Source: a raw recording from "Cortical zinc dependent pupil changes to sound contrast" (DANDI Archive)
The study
The authors play background sounds (dynamic random chords) of equal mean level but low or high contrast (narrow or wide spread of sound levels) to awake head-fixed mice, image auditory cortex and film the pupil. They ask whether contrast changes pupil diameter and whether this depends on zinc released at cortical synapses, using the extracellular chelator ZX1, vehicle, and mice lacking the zinc transporter ZnT3.

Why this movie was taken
It is one baseline trial of many, from a ZnT3 wild-type male (AA0325, 44 days old) before any chelator. Two-photon imaging of right auditory cortex, 5 frames/s, 0 to 33.8 s; virally delivered GCaMP6f (CaMKII promoter, mainly excitatory neurons) brightens as calcium rises with firing. Left: fluorescence. Right: dF/F against each pixel's 25th percentile in this clip, black -7.0% to white +57.6%; field-wide mottling can be the brain shifting in depth. No sound 0-4 s; low contrast (50-60 dB) 4-14 s; high contrast (40-70 dB) 14-24 s; then no sound. The eye is not shown. Authors' motion-corrected copy, smoothed over three frames, borders cropped; scale not recorded; the picture may be rotated or mirrored.

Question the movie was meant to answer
Does fluorescence in auditory cortex change with sound onset, contrast switch or sound offset, and if so where and when?

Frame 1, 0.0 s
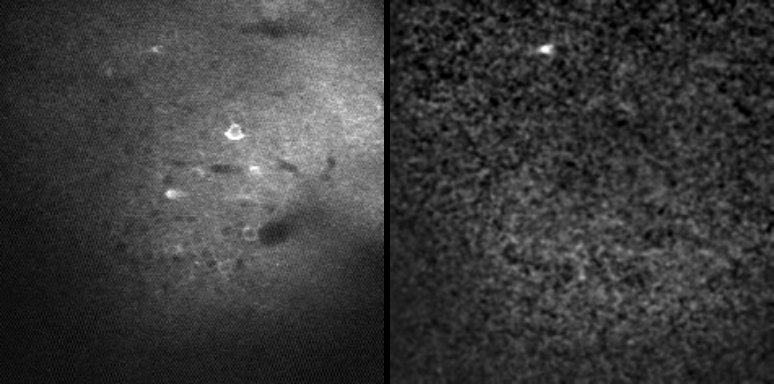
This is a patch of auditory cortex in an awake mouse, where excitatory neurons receive sound-driven input from the thalamus and from one another. When they fire, calcium enters through voltage-gated channels and GCaMP6f brightens within a few hundred milliseconds, then fades as the calcium is cleared. A few cell bodies stand out as rings because the sensor fills the cytoplasm and is largely kept out of the nucleus. The haze between them is neuropil, the mixed axons and dendrites, and the dark streaks and oval are probably blood vessels, which carry no sensor and absorb light. This wild-type mouse has ZnT3, which loads zinc into the vesicles of many glutamatergic terminals. Released zinc can tune postsynaptic receptors, and in other work it shapes cortical sound gain (PMC5876454). Here, before any chelator, the trial asks how the intact circuit responds to sound onset, a contrast switch and offset.

The cortex is now in silence. Most of it sits within a few per cent of its resting level, though the neuropil around the dark nuclei is already about 7-10% up, so the tissue is not fully at rest. One small soma or process, away from the brightest ring-shaped cell, is clearly above its baseline, so it is probably firing spontaneously. The brightest ring is not raised in dF/F: its brightness reflects strong expression or steadily high calcium, not a transient.

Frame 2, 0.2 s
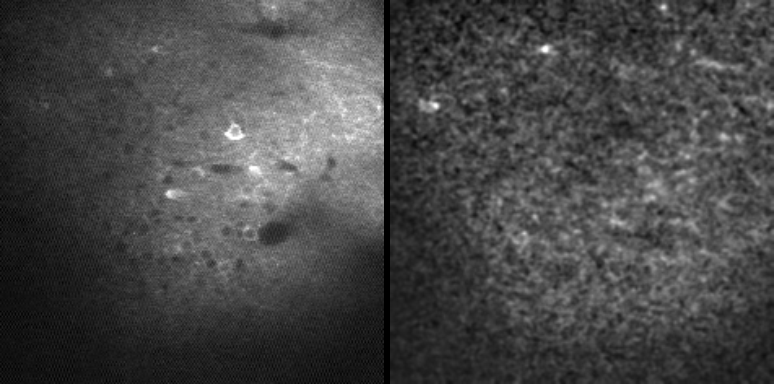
Still in silence, calcium signal rises across the whole patch within a fifth of a second. Mean dF/F roughly doubles, from about 5% to 10%, and every region of neuropil takes part, so many axons and dendrites are probably active together, driven by recurrent cortical input or by the animal's own state. A second small soma or group of processes, off to the side of the field, has also risen clearly above baseline, while the first remains raised, as expected from GCaMP6f's slow decay and the three-frame smoothing. The experiment's sound has not begun, so this is probably spontaneous activity, although a reaction to the start of scanning is possible.

A few short, thin streaks that look like dendrites or axons have appeared beyond the brightest ring cell. The dark, sensor-poor nuclei also stand out more sharply, partly because the clip's first frame is noisier, so a slight shift in depth may have brought some of these fine processes into focus. The streaks are therefore weaker evidence of firing than the compact new signal.

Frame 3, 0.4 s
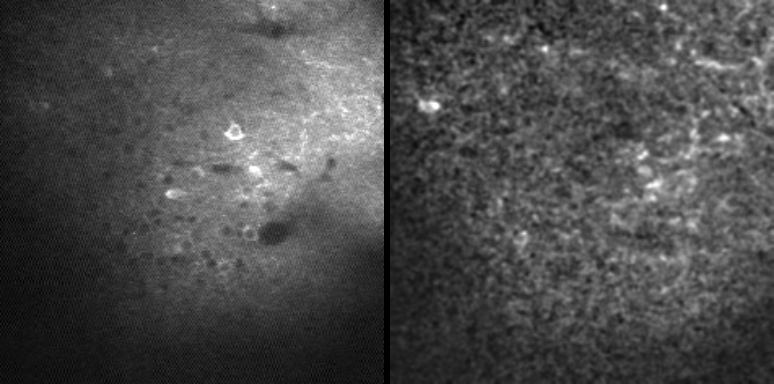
In continuing silence, the shared neuropil lift has grown to about 12% on average, and to about 16-18% in the regions rich in fine processes. On top of it, calcium signal is gathering in a local group of neuronal elements beside the brightest ring cell. Several small spots around the neighbouring bright soma now stand well above baseline, along with thin, branching segments that look like dendrites or axons and a longer process farther off. The ring cell itself rises only to about 5%, so the tissue does not brighten uniformly. One explanation is a spontaneous population burst in which a few neurons take part strongly, with spikes and synaptic input raising calcium in their processes. However, a small depth shift could bring the same fine processes into focus together, and they also look crisper in the raw fluorescence, so shared firing remains a guess.

The first active soma or process has dimmed, consistent with calcium clearance after a brief event, while the second is still climbing. Their separate timing supports independent spontaneous activity.

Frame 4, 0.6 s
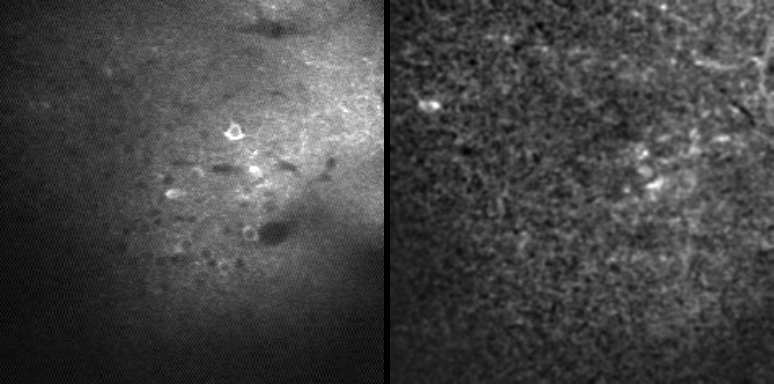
The shared neuropil lift has begun to fall, from about 12% to 10%, while the local calcium signal beside the ring cell persists rather than spreading. The spots flanking the bright soma near the ring cell remain well above baseline and the soma between them stays moderately raised, while a small ring-like profile farther away has faded. If this is firing, its strongest part is confined to a few neurons or their dendrites. Calcium may still be entering, but GCaMP6f's decay and the three-frame smoothing could also hold the signal up without new spikes.

The side-lying soma or process group is also still raised, slightly less than before, as expected while calcium is being cleared.

Near the field's edge, a thin dark streak has deepened in dF/F as thin processes beside it brightened. That pairing suggests a vessel or fibre shifting slightly with the brain, so tissue motion remains a rival explanation for the cluster too. No sound has played, so none of this is a response to the experiment's sound.

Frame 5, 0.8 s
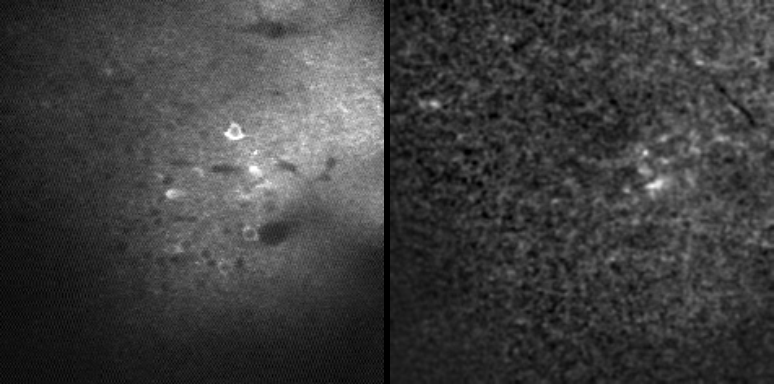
The calcium signal in the silent cortex is shrinking back to a small core. The group of processes lying off to the side has fallen much closer to baseline, about 0.6 s after it rose, a time course that fits a brief spontaneous event followed by calcium clearance. The thin branches and longer processes beyond the bright soma have also dimmed, but the elongated element beside that soma stays about as high as before, and the soma and its small flanking spots remain moderately raised. This uneven decline suggests that a few neurons or dendrites are still firing, or took up more calcium and are clearing it later.

The dark streak near the edge has become longer and more continuous even as neighbouring processes faded. It is probably a small vessel or other sensor-poor gap moving into focus, so a changing imaging plane could also account for some of the fading.

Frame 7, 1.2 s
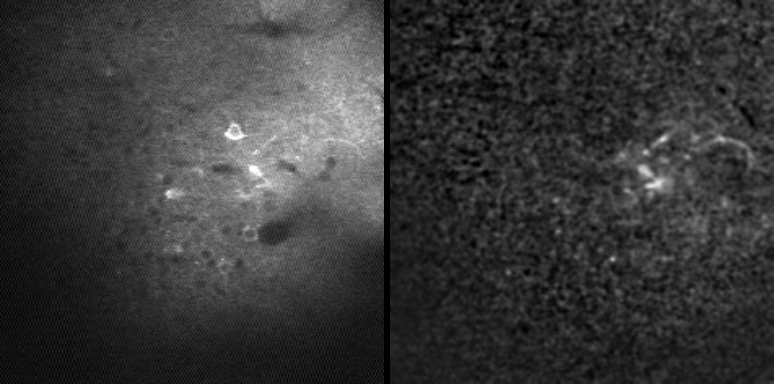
The shrinkage I described at 0.8 s has reversed: calcium signal is rising again in the bright soma beside the ring cell and in several thin processes around it. The soma has climbed steadily, while the elongated element next to it has stayed high, so the two now form one strong core. A short process nearby has brightened too. Farther out, a long curved neurite, probably a dendrite or axon, has gone from faint fragments to a continuous arc, now also visible in the fluorescence. Renewed spontaneous firing could do this, with calcium entering the soma and its neurites, but I cannot see the arc join this soma.

The arc could equally have drifted into focus, as the dark streak near the edge has shortened and broken up over the same interval, which firing would not explain. The ring cell is still not raised, and the side-lying group has returned to baseline. The cortex is still in silence.

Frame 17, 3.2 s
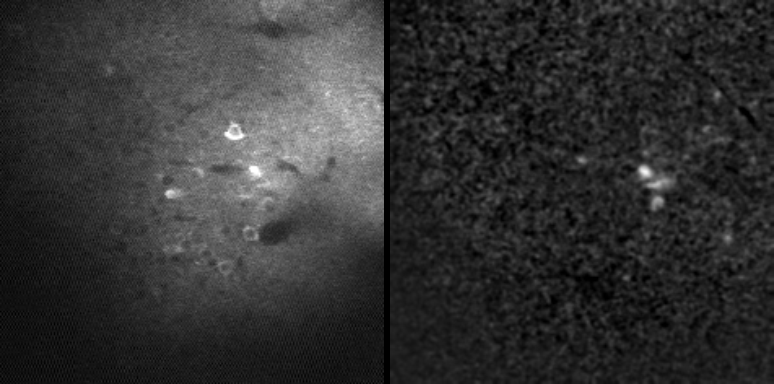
The bright soma and the elongated element beside it have gone through a strong calcium event in silence. The elongated element had stayed near 40% since 0.4 s, and the soma dipped to about 20% at 1.6 s. Both then climbed steeply to 2.2 s, to about 40% in the soma and 70% in the element, stayed high to about 2.8 s, and have now fallen, the elongated element further. A fast rise, a plateau and then a decline fit a burst of spontaneous spikes followed by calcium clearance. The small flanking spots peaked with them and have faded, so they may be dendrites of the same cell or of co-active partners. The neuropil rose and fell by about 3% over the same seconds, and a small process on the other side of the ring cell was briefly raised near 2.6 s, so the activity was not confined to the pair.

A third, rounded profile next to the pair, probably another soma, emerged from a diffuse glow later and remains raised as they fall, suggesting a neighbour with its own timing.

The curved neurite dimmed while the soma was climbing, lingered to about 3.0 s and is now disappearing as the pair falls, so its timing neither ties it to this soma nor excludes it. The deepened dark streak and the ring cell's altered outline favour a depth shift, which could also have revealed the third profile and exaggerated the final dimming.

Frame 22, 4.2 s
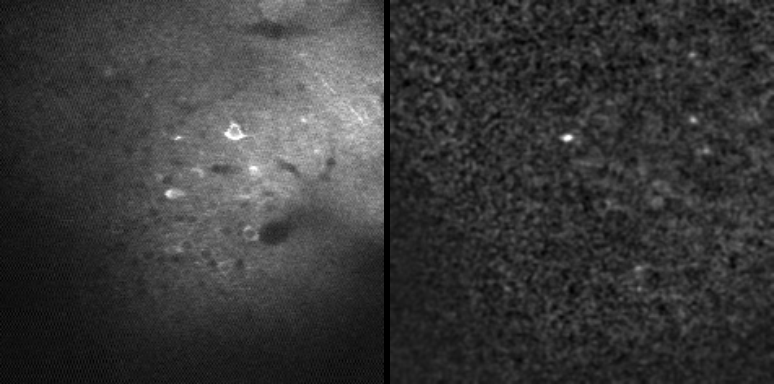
As the low-contrast sound begins, a faint calcium lift spreads through the whole patch while the earlier spontaneous event finishes clearing. Mean dF/F has risen from about 1% at 3.6 s to about 4.5%, in every region of neuropil, starting in the frames around onset. This is a candidate onset response in axons and dendrites, and three of five other mice's trials step up at the same time. But lifts of this size also arose here in silence, and movement could produce one.

The bright soma and the elongated element beside it dimmed steadily from 3.2 s and are almost at baseline. The rounded neighbour faded more slowly and is still faintly raised. This smooth, staggered decline began before sound and fits calcium clearance.

A compact element on the other side of the ring cell, probably a small process or the edge of a soma, appeared weakly at 4.0 s and is now the strongest signal, about 70% up. Allowing for smoothing, its rise falls just after sound onset. It had also been raised to about 27% at 2.6 s in silence, so one trial cannot exclude chance firing. Fine fibres have come into view near the edge, new small spots have appeared and the dark streak is gone, so a depth shift is a rival there, although the dark nuclei keep their outlines. The ring cell shows no clear rise.

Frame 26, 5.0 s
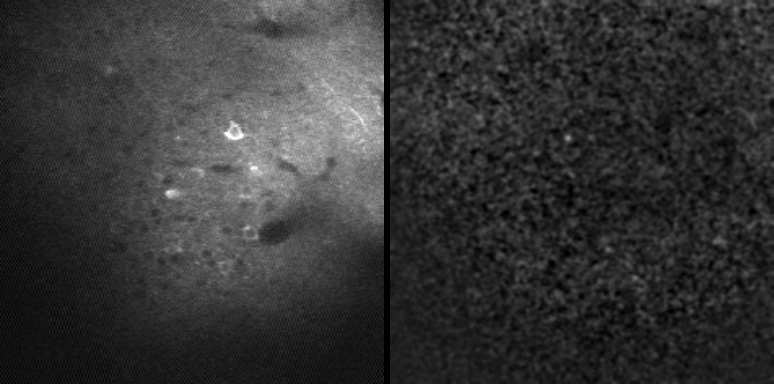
One second into the low-contrast sound, the brief lift that followed onset is fading, so this patch of cortex shows no lasting response. Mean dF/F held near 4.5% until 4.4 s and has declined to about 3%, as a transient onset response in the neuropil would, though a small movement at sound start could look similar. The small process or soma edge beside the ring cell stayed strongly raised from 4.2 to 4.6 s, then fell quickly and is only a faint point by 5.0 s. That plateau and fall fit a short burst of spikes or a local dendritic calcium event followed by clearance. Its timing would also suit a transient onset response, but only repeated trials could separate that from chance firing.

The other small spots have faded too, so there is no sign of strong, sustained excitation here. Average population firing could still change too weakly or sparsely to see in one trial.

Focus remains a rival: the straight fibres near the field's edge have given way to a curved one, and a faint partial ring has appeared beside the fading process. A depth shift may therefore have hastened its loss.

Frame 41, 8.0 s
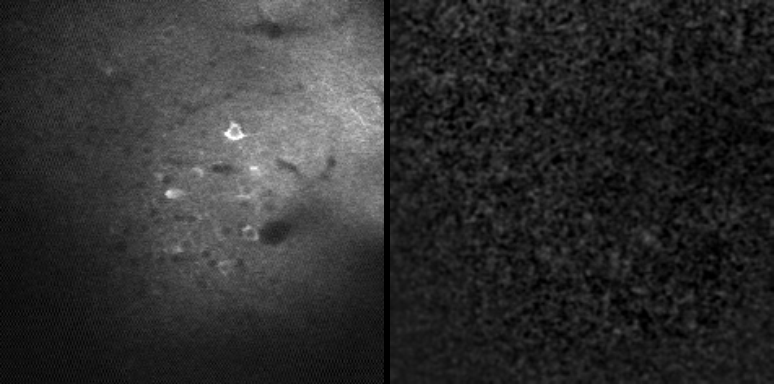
Four seconds into the low-contrast sound, this patch of cortex is quiet: the bright soma and its partners, the process beside the ring cell and the neuropil all sit near baseline. In other work, auditory cortical excitatory neurons often fire sparsely and adapt to continuing sound, so low calcium here need not mean the circuit is ignoring the sound. A few spikes per cell could be lost in the noise.

The clearest exception was a small element, probably a dendrite or axon segment, near the field's edge by the fibres. It rose to about 19% at 6.4 s, fell to less than half of that by 7.0 s, returned to about 20% at 7.6 s and is now nearly gone. Two brief calcium events, the second starting before the first had cleared, would fit. Drift in and out of focus also would, since the nearby fibres and the ring cell's side process keep changing. The faint lift beside the ring-shaped soma next to the presumed vessel barely exceeds background flicker.

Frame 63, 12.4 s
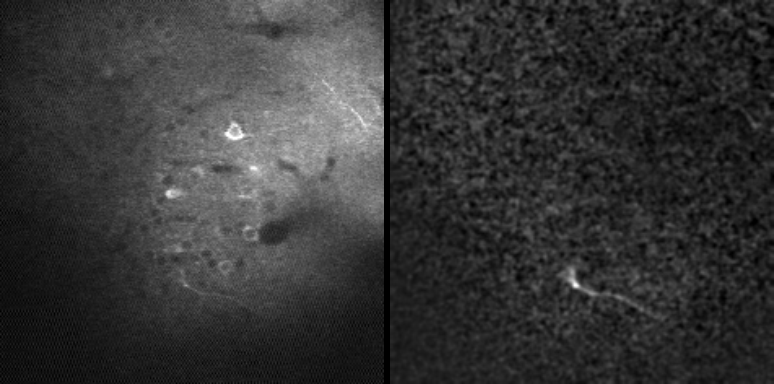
A single long neurite at the edge of the soma cluster has switched from undetectable at 11.6 s to strongly raised along its whole visible length. Its signal is highest where it forks and weakens along the shaft, so it is probably a dendrite near a branch point, though an axon is possible. Back-propagating spikes or a local dendritic calcium spike could load it this way. Sampling is too slow to show where the calcium began.

The dark nuclei and ring-shaped somata around it keep their outlines, which favours a calcium event in one cell over a large change of focus, although such a thin neurite could be revealed by a small one. At the same moment the neuropil across the whole field rises by about 3% from a baseline near zero, so the cell may be joining a weak population-wide event, perhaps tied to arousal or a small movement. All this comes more than 8 s into the low-contrast sound and before the contrast switch, so it is locked to neither transition.

Earlier, the small element beyond the edge fibres had a third and larger event, peaking near 9.4 s at about 32%, faded by 10.2 s and was gone by 11.0 s. The bright soma and ring cell barely change, so strong activity remains sparse.

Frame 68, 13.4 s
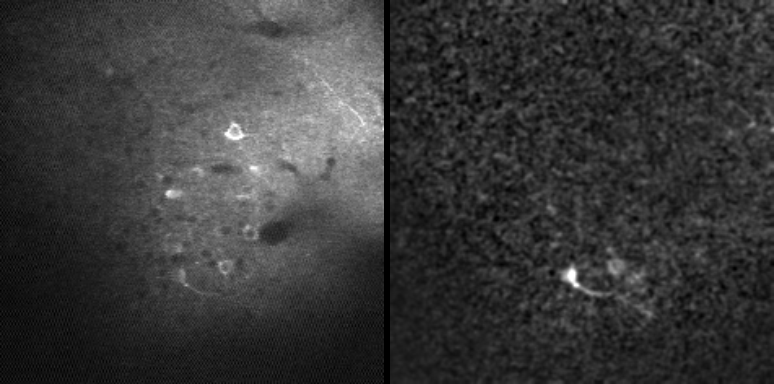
The neurite's calcium signal is now concentrating at its forked end instead of decaying. That end climbed through 12.8 s to about 40% and has now reached nearly 50%, while the outer shaft weakened and then partly returned. GCaMP6f would be fading within this second after a single brief event, so repeated spikes or prolonged local calcium entry are more likely, if this is firing.

A ring-shaped soma just inside the neurite's curve, faintly raised at 13.2 s, is now clearly above baseline. It may be starting to fire, but I see no connection showing that the neurite belongs to it.

The shaft has also changed course, from nearly straight to a curve with an offset outer segment. Calcium cannot reshape a neurite this way, so the focal plane has probably moved a little or a second branch has lit up. The surrounding nuclei keep their outlines, so the movement is small and does not by itself explain the bright forked end. Small spots by the edge fibres have appeared too. All of this precedes the contrast switch. The bright soma remains near baseline, while the neuropil has stayed about 3-5% above its earlier level since 12.4 s.

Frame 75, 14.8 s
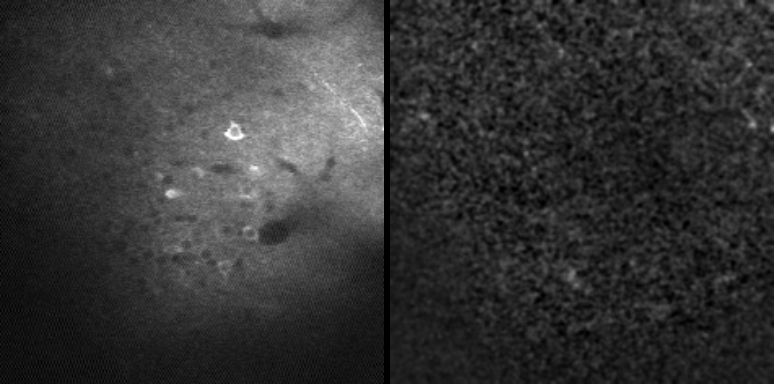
The neurite's calcium signal has run down across the switch to high contrast, and 0.8 s into the wider-ranging sound this patch shows no strong, lasting response. The forked end held high to 13.6 s, then fell over about a second to about 14%, a pace that fits clearance after the last spikes or local calcium entry.

Several brief changes do cluster at the switch. A spot at the far end of the shaft was weakly up at 13.8 s, reached about 50% at 14.0-14.2 s and was nearly gone by 14.8 s. A straight process appeared at 14.0 s and had vanished by 14.4 s, and the neuropil rose by a further 1-2%, most around the somata. Because smoothing spreads each rise into the frame before it, these could be a short response to the switch. They could also be a brief movement or chance, since lifts of this size have occurred without any transition.

The ring-shaped soma's signal fell by half or more between 13.6 and 13.8 s, fast even for GCaMP6f, so it may have had only a small, brief event or slipped slightly out of focus. The bright soma and main ring cell stay near baseline; only a short segment of the edge fibres remains modestly raised.

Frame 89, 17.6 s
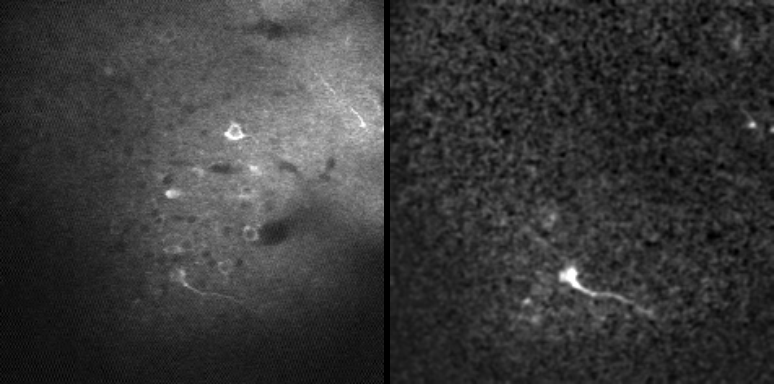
The neuron whose calcium signal had nearly cleared by 14.8 s has become active again during the high-contrast sound. Its compact end brightened by 15.2 s, climbed to about 50% by 16.6 s, dipped slightly, and has now jumped to about 65% along with a long process. This stepwise rise over more than a second fits repeated spikes adding calcium faster than it is cleared. The end is now a rounded, tapering body in the fluorescence too, so what I called a forked dendrite is more likely a small soma, or the thick base of a dendrite, giving off the process.

The outer process was faint and broken at 16.2 s, nearly lost at 17.2 s and continuous by 17.6 s. Nearby spots and a faint line appeared with it, so a small depth shift may have helped to reveal the thin process. The dark nuclei and ring-shaped somata around it keep their outlines, so the body's own rise is better explained by firing.

The rise follows the contrast switch by about a second, but the same element was active during low contrast, so this trial cannot tie it to contrast. The neuropil sits about 5% above its quiet level, no more than it reached before the switch, so the strong activity is still local.

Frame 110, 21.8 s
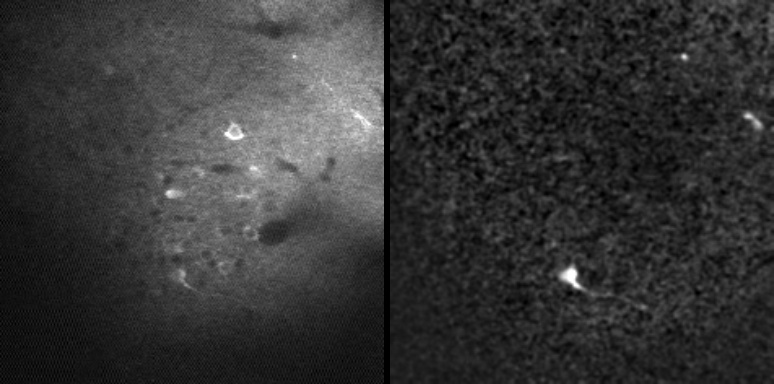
The same small neuron is still active late in the high-contrast sound, with its calcium rising and falling in waves. Its body peaked near 18.0 s at about 80%, sank to a plateau near 46-50% from 18.6 to 20.0 s, peaked again near 21.4 s at about 95% and is now easing, without ever reaching baseline. Repeated bouts of spiking with partial clearance between them would fit, and the neighbouring nuclei look much the same throughout. The outer process changed most, perhaps because a thin neurite gains and clears calcium faster, or because it slips in and out of focus.

A second bright, tapering soma, not the one that burst before the sound, also had a separate brief event: near baseline at 19.0 s, about 40% up at 19.4-19.6 s and mostly cleared by 20.2-20.4 s. Its whole body brightened while nearby nuclei kept their outlines, so a short spike burst is more convincing than drift. It rose during its neighbour's dip, suggesting independent firing. The soma that burst before the sound stays quiet.

The edge fibre changed from a long straight line to a short oblique segment as a new punctum appeared, so depth shift is likelier there. The neuropil wanders between about 3% and 6% without following either cell. Strong activity is sparse, and neither cell's timing is locked to the contrast switch.

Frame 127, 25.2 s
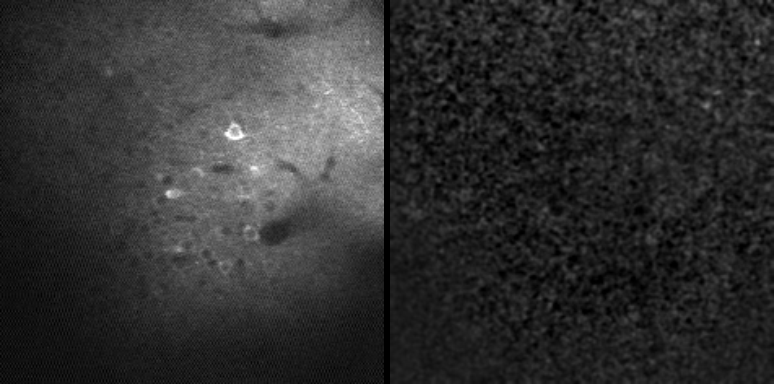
The small neuron's long bout of high signal ends at sound offset, in the way calcium clears after spiking stops. Its body stayed at about 50-55% through 23.8 s, then fell smoothly to 38% at 24.0 s, 10% at 24.6 s and about 4% by 25.2 s, with a time constant near 0.5 s. The dark nuclei and ring-shaped somata around it keep their outlines, so an end to firing explains this better than loss of focus. Sound may have been helping to sustain the firing, though the cell also started and paused in mid-sound, so one coincidence is not proof.

Focus did shift a little near the field's edge. The distant punctum halved between 23.6 and 24.0 s, and a thick fibre gave way to a thinner, straighter one.

The neuropil rose briefly from about 3% at 23.4 s to nearly 5% at 24.0-24.2 s, then fell to about 1%, its lowest since 12.2 s. All five other mice's trials also rise at offset. In other work auditory cortex responds to the end of sounds (PMC8673837), and sound can also trigger body twitches (PMC13326863). A small offset response is therefore plausible here, but movement is a rival. The bright soma and ring cell show no clear rise.

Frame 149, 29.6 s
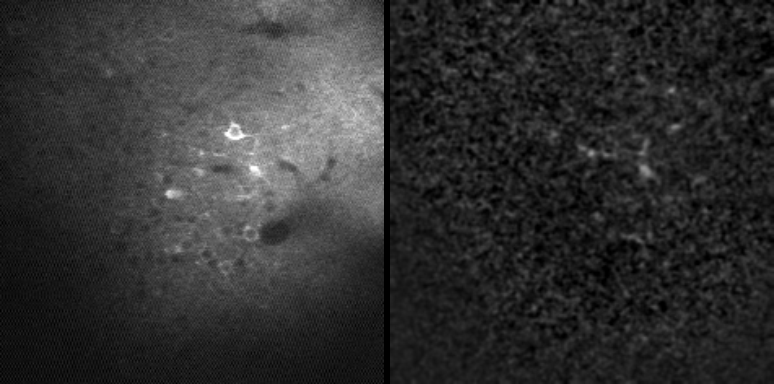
The cortex stayed near its resting calcium level until about 4 s after sound offset, apart from a faint field-wide lift of about 2% near 27.0 s, and signal then reappeared in separate places. A punctum by the edge fibres was raised at about 20% from 28.0 to 28.8 s but is gone now. A compact element far across the field, probably a small soma or process, rose by 28.6 s, peaked at 28.8 s and had faded by 29.4 s, which fits a brief spontaneous calcium event.

By 29.6 s the bright soma near the ring cell, the one that burst before the sound, has risen to just under 20% with a short branch, and a beaded process runs nearby. Spikes invading one neuron's dendrites could do this, though I cannot see the beaded process join the body. However, new fine processes have also come into view around the ring cell in the fluorescence as the edge punctum vanished, so a depth shift probably contributes.

The ring cell is barely raised and the neuropil stays within about 2% of baseline. At more than 5 s after offset, this looks like a return of sparse spontaneous activity, partly mixed with motion, rather than an offset response.

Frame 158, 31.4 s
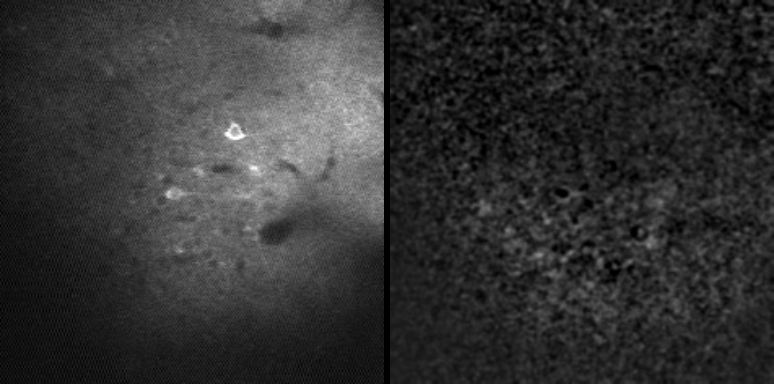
The spontaneous signal near the ring cell has ended, and the brain itself then appears to move. By 30.0 s the short branch and beaded process were gone, leaving a faint remnant in the soma-like body that faded by about 30.4 s. GCaMP6f can fall this fast after a brief burst, but the fine processes around the ring cell also left the fluorescence, so loss of focus probably contributed. The cortex then sat near baseline.

A patchy lift began faintly at 31.2 s and by 31.4 s covers the neuropil among and beyond the somata. Several cell-sized profiles drop below baseline at the same moment, including the ring-shaped soma beside the presumed vessel, whose outline has nearly dissolved in the fluorescence. Calcium clearance would not erase a resting cell's outline in a fifth of a second, so tissue is probably shifting in depth. Movement or arousal could also raise neuropil activity, but this frame cannot separate that. At more than 7 s after offset, it is not evidence of a sound response.

